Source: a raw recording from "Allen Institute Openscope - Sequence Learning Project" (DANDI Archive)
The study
Head-fixed mice passively watch three 2 s greyscale natural movie clips (A, B, C) while two-photon imaging covers four visual cortical areas at two depths each. Random-order sessions come before and after training on a fixed A-B-C sequence, to ask whether cortical neurons come to predict it.

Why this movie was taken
A random-order session with no earlier training on record, 22 min in. Awake female Cux2-CreERT2;Camk2a-tTA;Ai93 mouse, 157 days old; V1, 275 µm deep. GCaMP6f in upper-layer excitatory neurons brightens when a cell fires. Left: fluorescence, fixed contrast. Right: same field as dF/F against each pixel's clip median, 0% black to +50% white; flickering speckle is noise. 142 frames over 59.25 s (about 0.42 s apart), 4 raw frames averaged each, motion-corrected, smoothed; 1.19 µm pixels. Brief events are blurred and steady activity is hidden on the right. Mean running speed 0 cm/s throughout. Onsets (s): A 0.8, 2.8, 18.8, 20.8, 22.8, 24.8, 36.8, 44.8; B 6.8, 8.8, 12.8, 14.8, 16.8, 50.8, 56.9, 58.9; C 4.8, 26.8, 32.8, 34.8, 40.8, 52.8; grey 10.8, 28.8, 30.8, 38.8, 42.8, 46.8, 48.8, 54.8. A is already on at 0 s.

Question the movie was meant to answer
Which parts of the field change in brightness, when, and is there any relation to the clips or grey screen?

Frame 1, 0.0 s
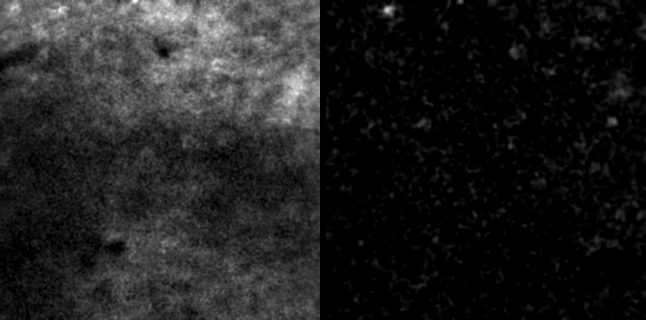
The system is a patch of upper-layer excitatory neurons in primary visual cortex, about 275 µm down, embedded in a felt of dendrites and axons. Visual input from thalamus and neighbouring cortex depolarises these cells. When they spike, calcium enters through voltage-gated channels and GCaMP6f brightens, rising over tens to hundreds of milliseconds and decaying more slowly. In other V1 recordings, natural movies drive small, selective subsets of such neurons, while local inhibition keeps most quiet. Here the mouse has no recorded sequence training and the clips come in random order, so this is a baseline: the test is whether any cells follow A, B, C or grey before prediction could be learned.

The mouse is stationary with clip A already on, and the population looks mostly quiet. On dF/F, a compact, roughly soma-sized spot near one edge and a weaker one on the opposite side stand above the noise and are probably active cells; a fainter, diffuse patch nearby may be neuropil. In raw fluorescence, individual somata barely separate from the neuropil glow. Small dark gaps are probably blood vessels, which lack GCaMP. Half the field is dimmer, perhaps from vessel shadowing or uneven expression, so activity there will be harder to detect. One frame cannot link any spot to clip A.

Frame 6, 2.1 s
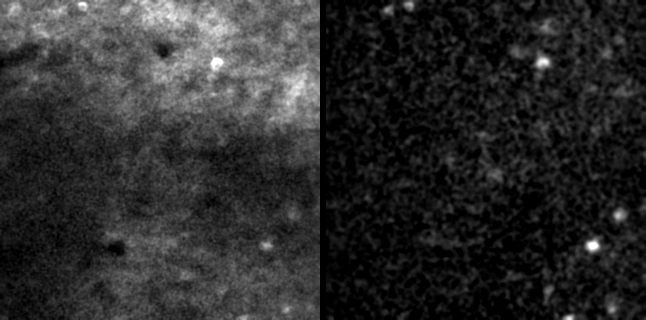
A small, scattered group of V1 neurons fires almost together late in this interval, about 1.3 s into the second showing of clip A. Between 1.7 and 2.1 s, one soma in the brighter half and two in the dimmer half go from background to strong dF/F, with partners near the edges. The jump within one averaged frame fits short spike bursts loading GCaMP6f with calcium. Shared visual drive is a likely cause, since the cells are not clustered, but a spontaneous burst of network activity would look similar.

If clips run back to back, 0.0 s falls at nearly the same point in the previous A. The strong cells were dark then, so their response is not reliably tied to A so far. However, the edge soma that was bright at 0.0 s fades by 0.8 s and returns, more weakly, at 2.1 s, so one cell at least has fired at this clip phase twice. Two different neurons close to the lower vessel, about 20 µm apart, flicker at 0.8 and 1.7 s. The field rises by several per cent from 1.7 s, probably through shared neuropil input, though a slight focus shift could look similar.

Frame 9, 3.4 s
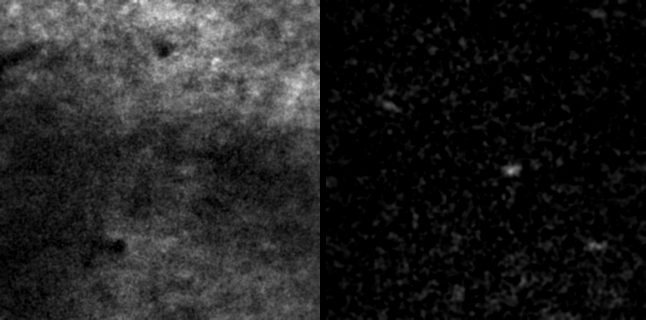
The shared burst ends quickly, and the cells do not shut off together. By 2.5 s the soma in the brighter half and most of its weaker partners have fallen nearly to baseline, as expected if brief firing stopped and pumps and buffers cleared the calcium from GCaMP6f. One dimmer-half neuron stays strong at 2.5 s, weakens by 2.9 s and is only faint at 3.4 s. It probably fired longer or took on more calcium; display saturation hides its true peak. The faint field-wide rise disappears along with the burst, which favours shared neuropil activity over a focus shift without ruling the latter out.

The start of the next clip A at 2.8 s brings no broad response. By 3.4 s, however, a different soma-sized spot near the centre has become active, and a weak one in the upper part of the field spans 2.9 and 3.4 s. Activity has passed to other cells, but one occurrence cannot tie them to A. About 4.1 s will match the burst's clip phase and test whether it recurs.

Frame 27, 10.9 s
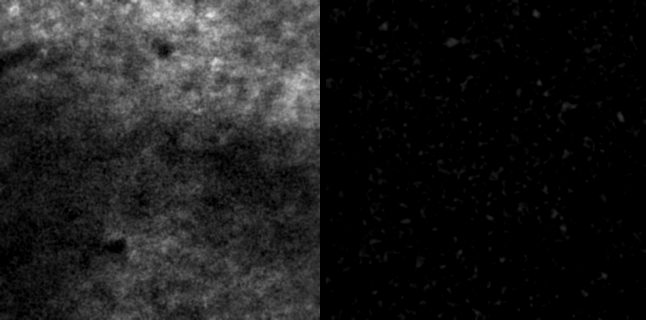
V1 keeps firing in sparse, shifting subsets, and A and B both begin to show phase-related activity. At 4.2 s, 1.4 s into A, the dimmer-half neuron that led the 2.1 s burst brightens again to about 30% dF/F, after falling almost to baseline. A soma near the side border that was weakly active at 0.0 s joins it. The response is brief, gone by 4.6 s, but its timing matches the earlier A. The brighter-half soma of that burst does not return, so recruitment is only partly repeated.

During C, a strong cell near the lower edge lights up at 5.9 s, and a wider group follows by 6.3 s.

The two B showings run a similar course. The field is dark 0.3–0.4 s in, rises to about 3% above its median by 1.2–1.3 s and falls again by the clip's end. The somata differ: a central cell, distinct from the 3.4 s cell, is strong at 8.4 s, and several scattered others at 9.7–10.1 s. This suggests B drives shared input, probably carried by neuropil, more consistently than individual cells, though two repeats could coincide. By 10.9 s, as grey begins, firing has stopped and GCaMP6f has decayed.

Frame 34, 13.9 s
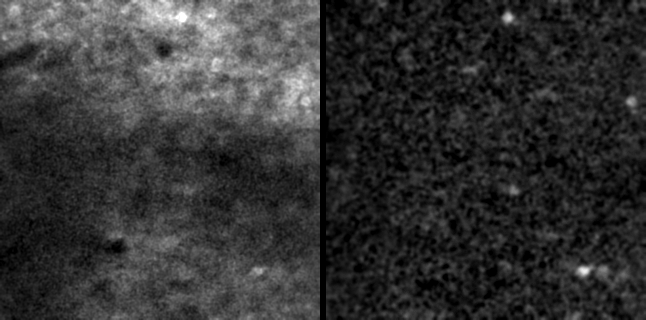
V1 shows that it can produce a scattered burst without a movie. The field is nearly quiet 0.5 s into grey, and at 11.8 s one dimmer-half neuron lights up. By 12.6 s, 1.8 s into grey, several widely spaced somata are active, including strong ones in the lower field, in the brighter half and at the edge beside the elongated vessel. This is late for a simple response to the end of B, so spontaneous or internally driven network activity is more likely.

At 13.0 s, about 0.2 s into B, a neuron beside the upper vessel is strong while the other grey-period cells fade. It was already brightening at 12.6 s, so its firing began in grey and is better read as the tail of the same network event than as a response to B onset. By 13.4 s it is faint, consistent with brief firing and GCaMP6f decay. At 13.9 s, 1.1 s into B, another subset has taken over, including a lower-edge cell, with a field-wide rise of about 6%, the largest so far. The two earlier B showings also brightened at this phase, so visual drive of shared input by B is gaining support, although a third repeat is still few.

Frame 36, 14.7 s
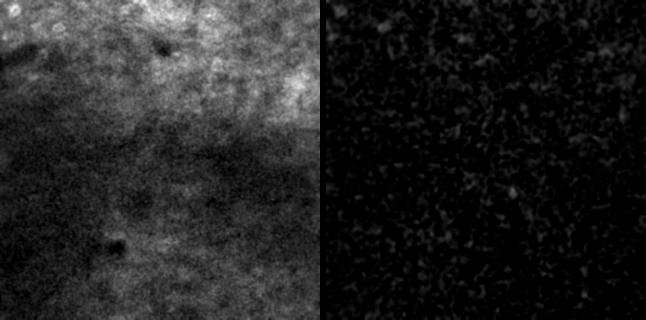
The V1 burst is handed to other cells and then dies away before clip B ends. By 14.3 s, 1.5 s into B, the lower-edge neuron has dropped to a faint remnant, consistent with firing having stopped and GCaMP6f losing calcium. Meanwhile, a cell near the centre strengthens and the soma at the edge beside the elongated vessel flares. That edge neuron also fired 1.2–1.6 s into the first B and, without a movie, at 12.6 s, so it may favour this part of B without depending on it. It falls from above 40% dF/F to baseline within one averaged frame, which probably means a very brief burst. The field shows no lateral shift that would explain its loss.

The central cell outlasts it faintly. A cell near the centre was also active 1.6 s into B at 8.4 s, but it lay about 11 µm away, roughly one soma, so the two are probably neighbours.

By 14.7 s, just before B repeats, the field-wide signal has sunk from its mid-B peak, as it did late in both earlier B showings. That fits waning shared input to the neuropil as the clip ends.

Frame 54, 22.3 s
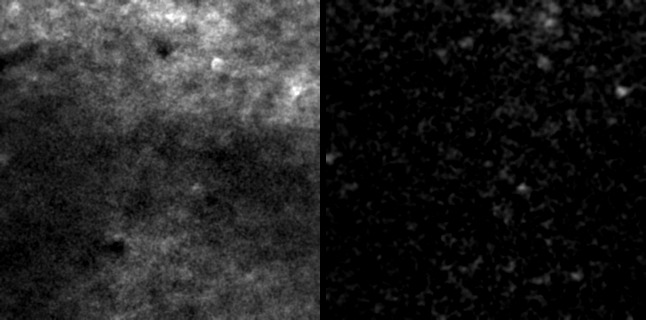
V1 repeats much of its burst when clip B repeats, a sign that B drives particular cells. At 15.5–16.0 s, 0.7–1.2 s into B, scattered somata fire with a field-wide rise. By 17.2 s, 0.4 s into the next B, nearly all have gone dark. Several then fire again at 17.6–18.1 s, the same phase: a strong lower-field neuron, an upper neuron near the upper vessel, an upper-border neuron and a lower-edge one. The near-silence between the two bouts argues against one long discharge.

Later in each B a neuron in the brighter half becomes strong, 1.6–1.7 s into the clip. A central cell is also strong late in B at 18.5 s and sits where the 8.4 s cell fired, again late in B. It returns just after A onset at 21.0 s, so it is not exclusive to B.

A recruits other cells. At 20.2 s, 1.4 s into A, the brighter-half soma of the 2.1 s burst is strong again, with two of its weaker upper partners. At 22.3 s, at the same phase, one of those partners recurs within only modest scattered activity, so responses to A vary in strength and membership.

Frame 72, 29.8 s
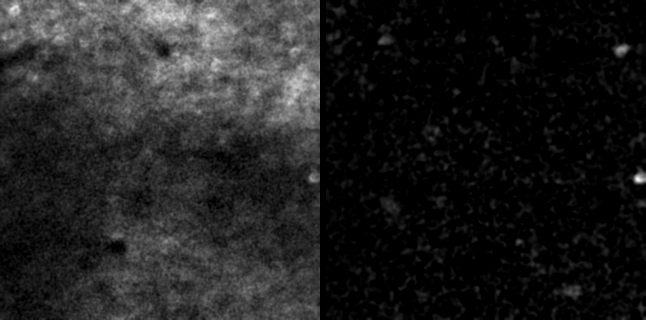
V1 stays in its sparse mode, with small sets of excitatory neurons firing and being replaced within about a second. Most cells are quiet 0.7 s into A at 23.5 s, and a lower-edge neuron is strong at 24.8 s, as A repeats. At 26.1 s the clip phase matches the 2.1 s burst, 1.3 s into A. The field-wide signal rises again, but the strongest cell is now at the upper border and the earlier dimmer-half cells stay dark, which weakens their A tuning. A modest soma a little below that border also brightens. It did the same at this phase at 2.1, 4.2, 20.2 and 22.3 s, making it the most consistent A candidate so far.

By 27.3 s, 0.5 s into C, a neuron beside the lower vessel and one at the upper edge are strong. The first also fired 0.7 s into the previous C. It is gone by 28.6 s and the second is a faint remnant, fitting calcium clearance. A lower neuron strengthens late in C, but similar signal there late in A at 22.7 s argues against exclusive C tuning.

At 29.8 s, 1.0 s into grey, two other somata are bright without a field-wide rise, probably from ongoing activity or a delayed clip-offset response. No B was shown.

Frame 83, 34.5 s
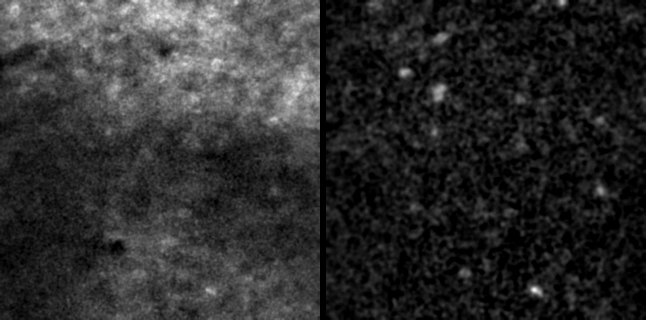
V1 fires strongly through most of a four-second grey screen, so its most sustained activity so far needs no movie. The first second of grey is quiet. The two cells bright at 29.8 s are then joined by several intense somata, mainly in the brighter half, including the edge neuron beside the elongated vessel. That neuron stays near 40–46% dF/F from 30.3 to 32.8 s and drops only at 33.2 s, far longer than GCaMP6f decay after one burst, which suggests sustained or repeated firing. Another at the opposite side dims at 31.9 s and then brightens again, indicating a second bout of spikes. Such persistence makes a simple offset response to C less likely; internally driven activity fits better.

Two lower neurons strong at 32.8 s were already strong at 32.4 s, so C did not start them. Most of the group is faint or gone 0.8 s into C. The field-wide signal also rises during the grey firing, to about 3% above its median at 31.1 s. It reaches 4% at 34.0 s in C, when a weaker, different set is active, so its size does not simply follow the bright somata. Shared neuropil input is likely.

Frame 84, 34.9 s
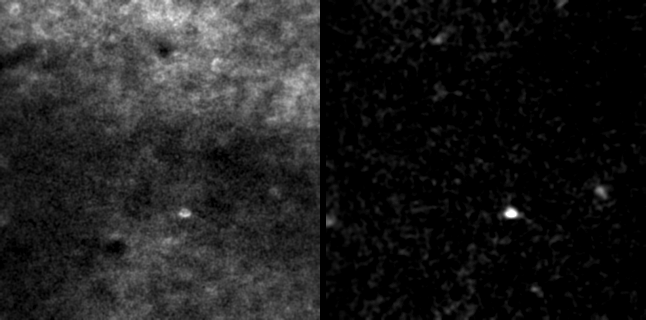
V1 narrows from scattered weak activity to one dominant neuron as C repeats. A soma just below the centre, in the dimmer half, jumps to strong dF/F and stands out even in raw fluorescence, which fits a short burst of spikes loading GCaMP6f with calcium. C restarted only about 0.1 s ago, and a faint patch already sat at this spot at 34.5 s, so firing probably began late in the previous C or spontaneously. Because each frame averages several raw ones, an onset response cannot be excluded; the C onset at 40.8 s can test this.

Most neurons active at 34.5 s, including two in the brighter half and the lower-edge cell, have dimmed, as calcium clearance would produce. One dimmer-half neuron near the side border stays moderately bright, so it probably fired longer. The field-wide signal collapses just as this soma flares, again separating it from single-cell firing; falling neuropil input or a focus shift could explain it.

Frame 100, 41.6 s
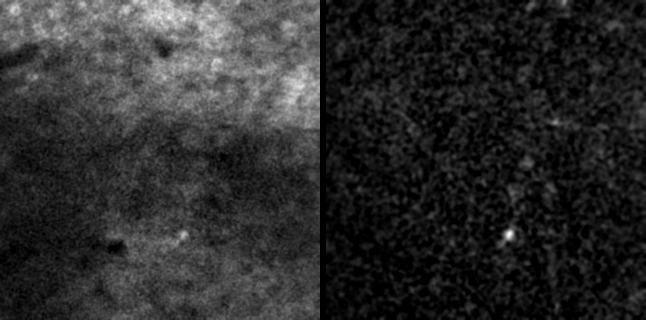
V1 fires one pair of neurons late in C, another set in A, then goes quiet in grey. At 36.1 s, 1.3 s into C, the previously dominant soma has faded and two others are strong. One of them, in the lower field, sits where a neuron fired late in the C at 28.6 s, so it is a C candidate. Both are dark by 37.0 s, 0.2 s into A, as calcium clearance would produce. By 38.2 s, 1.4 s into A, several upper neurons are intense, with weaker partners elsewhere. One of the upper cells lies within about 7 µm of the site that brightened at this phase at 26.1 s and in four earlier samples of A, which strengthens the A candidate. The dimmer-half cell of the 2.1 s burst also returns, at about half its first strength.

Grey leaves only a modest lower-edge cell at 39.5 s and near-silence at 39.9 s, unlike the vigorous earlier grey firing, so grey itself does not set activity. At 41.6 s, 0.8 s into C, a lower-field soma flares after a weak start at 41.2 s. It is not the 34.9 s neuron, which stays dark through this C onset. The field-wide signal was high at 37.0 s without bright somata, so neuropil can carry input that these cells do not follow.

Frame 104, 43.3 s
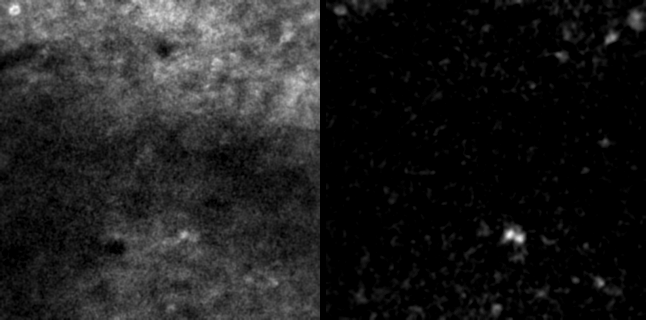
V1 repeats a late-C response in one neuron and then recruits others as grey begins. The lower-field soma of 41.6 s drops to a faint remnant by 42.0 s, probably because its spikes stopped and calcium cleared. At 42.4 s, 1.6 s into C, a neuron near the lower edge flares to display saturation, fades partly by 42.9 s and is nearly gone by 43.3 s. Its brightening and slower fall fit a brief spike burst followed by GCaMP6f decay. It occupies the same place as the neuron active late in C at 28.6 and 36.1 s, so its third appearance makes it the best C candidate, although similar signal late in A at 22.7 s shows it is not exclusive.

The other soma recovers weakly around grey onset and is strong again 0.5 s into grey, now with a bright source about 12 µm away, probably a neighbouring cell. It therefore fired a second bout without a movie, which argues against exclusive C tuning, although a C-offset response is possible.

At 43.3 s, scattered cells near the upper corners and lower edge also brighten while the field-wide signal falls.

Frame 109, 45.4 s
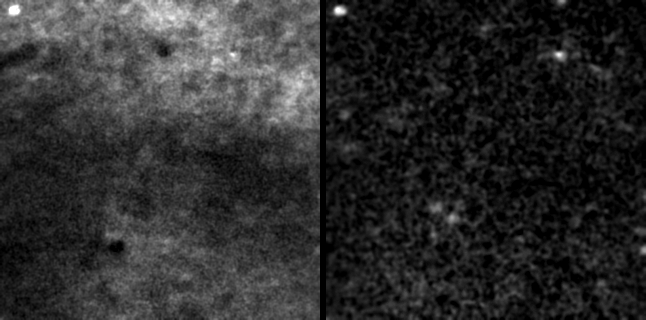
V1 again fires vigorously through grey, with activity passing between cells. The lower-field pair falls to a faint remnant by 43.7 s, fitting calcium clearance, although the simultaneous field-wide drop may exaggerate it. A ring-shaped soma at the corner beyond the elongated vessel jumps to display saturation by then and stays there through 45.0 s. GCaMP6f usually decays faster, so this cell probably kept spiking. Two upper cells and a lower-edge cell peak near 44.1 s; a neuron in the upper field follows at 44.5 s and has fallen by about half at 45.0 s. This staggered order fits internally driven activity better than one C-offset response.

A starts at 44.8 s without a broad somatic response: by 45.4 s the corner cell is dimming, one upper cell recovers and two weak central spots appear. The field-wide signal falls to its lowest level so far, about 6% below its median at 43.7 s, just as the strong grey firing begins, then rises after A onset, as it had by 37.0 s. That could be movie-driven neuropil, but the absence of a broad rise at 2.8 s keeps it tentative.

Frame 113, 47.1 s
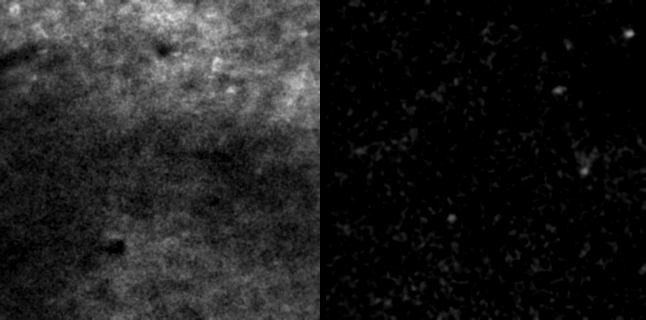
V1 fires a local trio in A, then several upper neurons that also fired in the previous A, before a lull. The two weak central spots at 45.4 s strengthen sharply by 45.8 s, 1.0 s into A, and a soma beside the lower vessel joins at display saturation. The three lie within about 35 µm, so shared local input or similar tuning could recruit them together. The vessel-side neuron has been clearly active before only during A, at 1.7 s and between 23.1 and 25.6 s, which makes it an A candidate with loose timing. All three dim by 46.2 s and fade further by 46.6 s, fitting a brief burst followed by calcium clearance.

At 46.2 s, 1.4 s into A, two upper neurons are strong in the same places as at 38.2 s, the same phase of the previous A, and only slightly weaker. The nearby A candidate site is faintly active too. This supports a phase-specific response to A, although other A showings lacked the two strong cells.

The corner cell fades, so its long bout has probably ended. By 47.1 s, 0.3 s into grey, only a few modest somata remain. The field-wide signal began falling before A ended, so grey onset did not start the decline.

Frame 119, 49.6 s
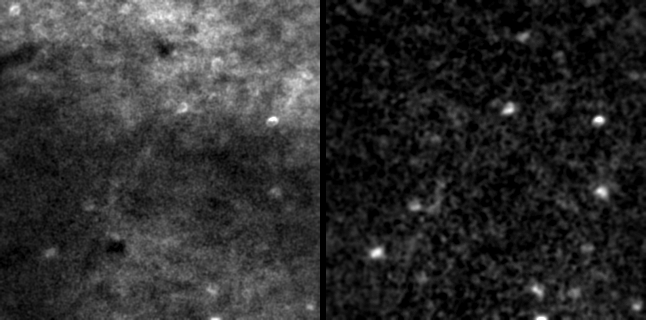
V1 restarts from near-silence without a movie, first one neuron and then a scattered burst. Firing bottoms out at 47.5 s, 0.7 s into a four-second grey stretch. One soma near the side border, where the bright half meets the dim half, is only faint then but clearly active by 47.9 s. It dips slightly, reaches display saturation at 49.2 s and stays strong at 49.6 s, which suggests a second spike bout. Neurons near the upper vessel fire at 48.3 s, one lasting to 48.7 s, and all are faint by 49.2 s as calcium clears. By 49.6 s, 2.8 s into grey, different somata are strong in both halves and at the lower edge, too late for a simple A-offset response. A faint streak beside one soma may be an active dendrite.

The field-wide signal jumps at 48.3 s with the screen still grey, so its rise after A at 45.4 s is weaker evidence for movie-driven neuropil. Internally generated input or a focus shift could explain both.

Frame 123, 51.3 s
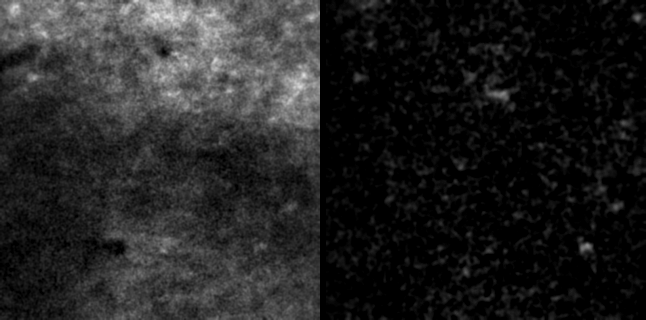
V1's grey-period burst hands off between neurons, then dies away around the start of B. By 50.0 s the soma at the side border is still strong and another has joined in the upper corner near it. The corner cell peaks at 50.4 s as a neuron just below the elongated vessel jumps to display saturation, 3.6 s into grey. These brief, staggered bouts without a movie again fit internally driven firing. The possible dendrite seen at 49.6 s is gone by 50.0 s while the soma beside it stays active; thin dendrites usually clear calcium faster, but this leaves its identity unsettled.

As B begins, another soma in the brighter half brightens, probably too early for a visual response. By 51.3 s, 0.5 s into B, most cells are near baseline, with only a modest lower neuron and an elongated remnant at that brighter-half site. V1 was also quiet early in B at 13.4 and 17.2 s, but similar lulls followed A and grey onsets. The field-wide signal and many cells were already declining by 50.8 s, so suppression by B is only a weak possibility.

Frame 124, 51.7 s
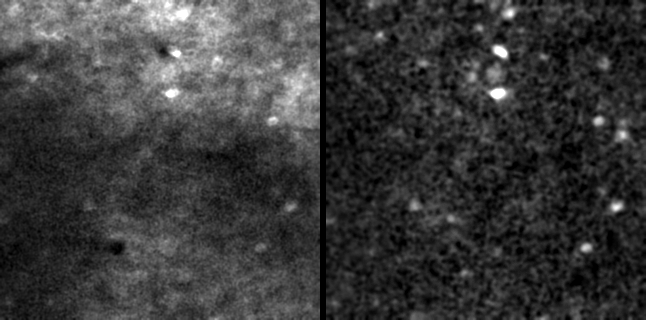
V1 breaks its early-B lull with a scattered burst 0.9 s into the clip. Two neurons in the brighter half, one beside the upper vessel and one just below it, reach display saturation within one averaged frame and stand out in raw fluorescence, fitting spike bursts loading GCaMP6f with calcium. The lower one sits where I saw an elongated remnant at 51.3 s, so it was re-recruited or had kept firing weakly. An upper-border neuron close to one that fired in four of the five earlier B showings is strong too. Cells along the side border and in the dimmer half also strengthen, two of which were already faintly or modestly active. A rounder, diffuse patch between the saturated pair may be an out-of-focus soma.

The field-wide signal jumps to about 7.5% above its median, its highest so far. All five earlier B showings took the same course: low in the first 0.4 s, then high around 1.1–1.6 s. A population input driven by this part of B is now the best explanation. Firing in grey and during A shows that V1 also produces bursts of its own; about 57.8 s can test the prediction again.

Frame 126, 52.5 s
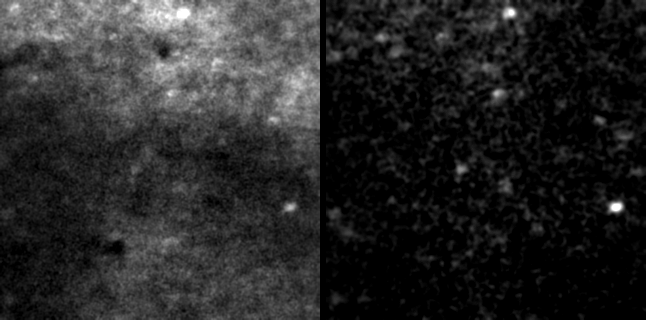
V1's mid-B burst breaks up cell by cell and is mostly over before the clip ends. The neuron beside the upper vessel dims sharply by 52.1 s, along with the diffuse patch below it, while the lower member of that pair stays at display saturation and fades only by 52.5 s. It probably fired longer. One dimmer-half neuron near the side border climbs to saturation by 52.1 s and holds, suggesting continued spiking. The upper-border cell dips and then returns strongly, probably a second bout, while a lower-corner cell appears only at 52.1 s. Two weak spots near the centre emerge 1.7 s into B, but their identity is uncertain.

The field-wide signal drops from about 7.5 to 1% above its median by 52.5 s, most deeply in the lower field, before C starts. It also fell from its mid-clip peak before the end of all five earlier B showings. The repeated rise and fall fits an input that follows the content of B and then wanes. Falls late in A show that a late decline is not unique to B, so active suppression by B need not be invoked.

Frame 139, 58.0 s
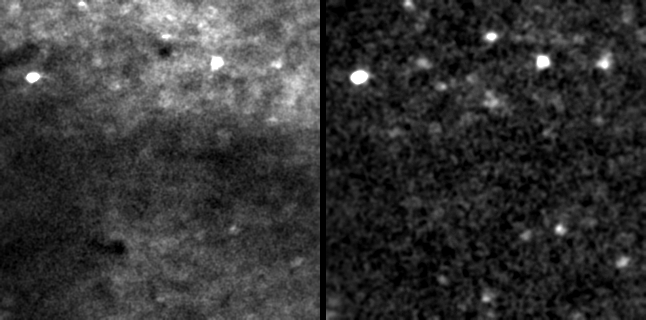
V1 falls nearly silent, bursts near the end of grey, then fires a new scattered burst 1.1 s into B. Early in C, two ring-shaped somata are modestly active; by 54.2 s they have faded and an adjacent pair near the upper vessel fires instead. Almost nothing remains at 55.5 s, 0.7 s into grey, as spiking stops and calcium clears.

Two neurons begin firing at 56.3 s, and by 56.7 s, 1.9 s into grey, at least five are strong, including the edge neuron beside the elongated vessel and two in the lower field. B did not start this activity. Most of it fades by 57.1 s, but the neuron below the elongated vessel stays at display saturation to 58.0 s and probably keeps spiking.

By 57.6–58.0 s other somata are strong in the brighter half, and the field-wide signal jumps from near its low to about 6% above its median. The pattern of low early and high mid-clip has now appeared in all seven B showings. The lower-field neuron from the burst pair at 16.0 and 17.6 s fires again and has been clearly active only in B. The strong dimmer-half cell from 52.1 s is absent, so recruitment of single cells varies while the population input recurs.

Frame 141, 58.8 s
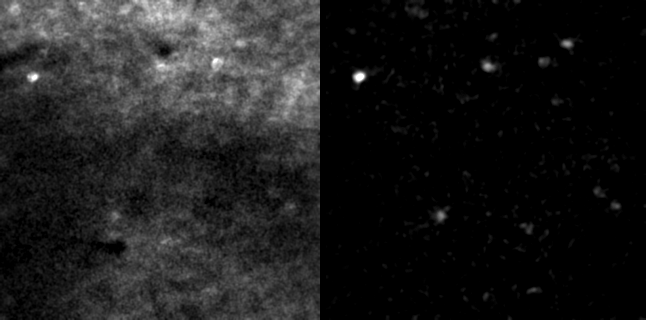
V1's mid-B burst passes to other neurons and then collapses just before B repeats. By 58.4 s the soma above the upper vessel and the lower-field cells have weakened, as brief firing and calcium clearance would produce, while one in the upper brighter half holds. Three others light up: one just below that vessel, one in the upper brighter half and one in the dimmer half near the side border. The last is at the position of the neuron that was strongest at 52.1–52.5 s, so it fires again 1.5 s into B. It is nearly gone by 58.8 s, so its burst was probably short this time. The neuron below the elongated vessel outlasts them all, probably with repeated spikes. A soma above the lower vessel appears only at 58.8 s, so firing has not stopped.

The field-wide signal plunges 1.9 s into B, as it fell before the end of every earlier B. The upper vessel looks larger mainly because the surrounding tissue has dimmed; its contrast with that tissue is little changed, so waning input explains the drop better than a focus shift. The population response to mid-B is consistent. Some neurons recur with it, but none fires in every showing.

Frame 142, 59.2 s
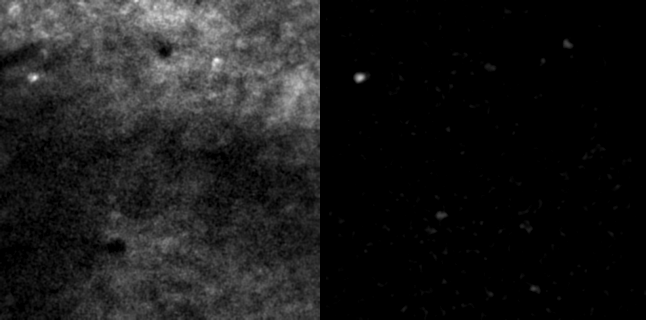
V1 ends the recording in a lull, with no sign that the second B recruits new cells. About 0.3 s after B restarts, every neuron active at 58.8 s has dimmed. The soma above the lower vessel, which appeared only then, is already faint, as expected if one short burst ended and GCaMP6f lost its calcium. The neuron below the elongated vessel leaves display saturation but remains brightest, so its long bout is probably ending; saturation hides how far it fell.

Visual signals normally reach V1 within about 0.1 s, so a strong onset response could already show. V1 was also quiet early in B at 13.4, 17.2 and 51.3 s. Here the decline began before onset, so fading activity explains it better than suppression by B. The low field-wide signal, about 5% below its median, also matches the early phase of most earlier B showings.

The movie stops before mid-B, so this last repeat cannot test the population response seen in all seven complete showings. Strong firing in grey shows that much activity is still internally driven.

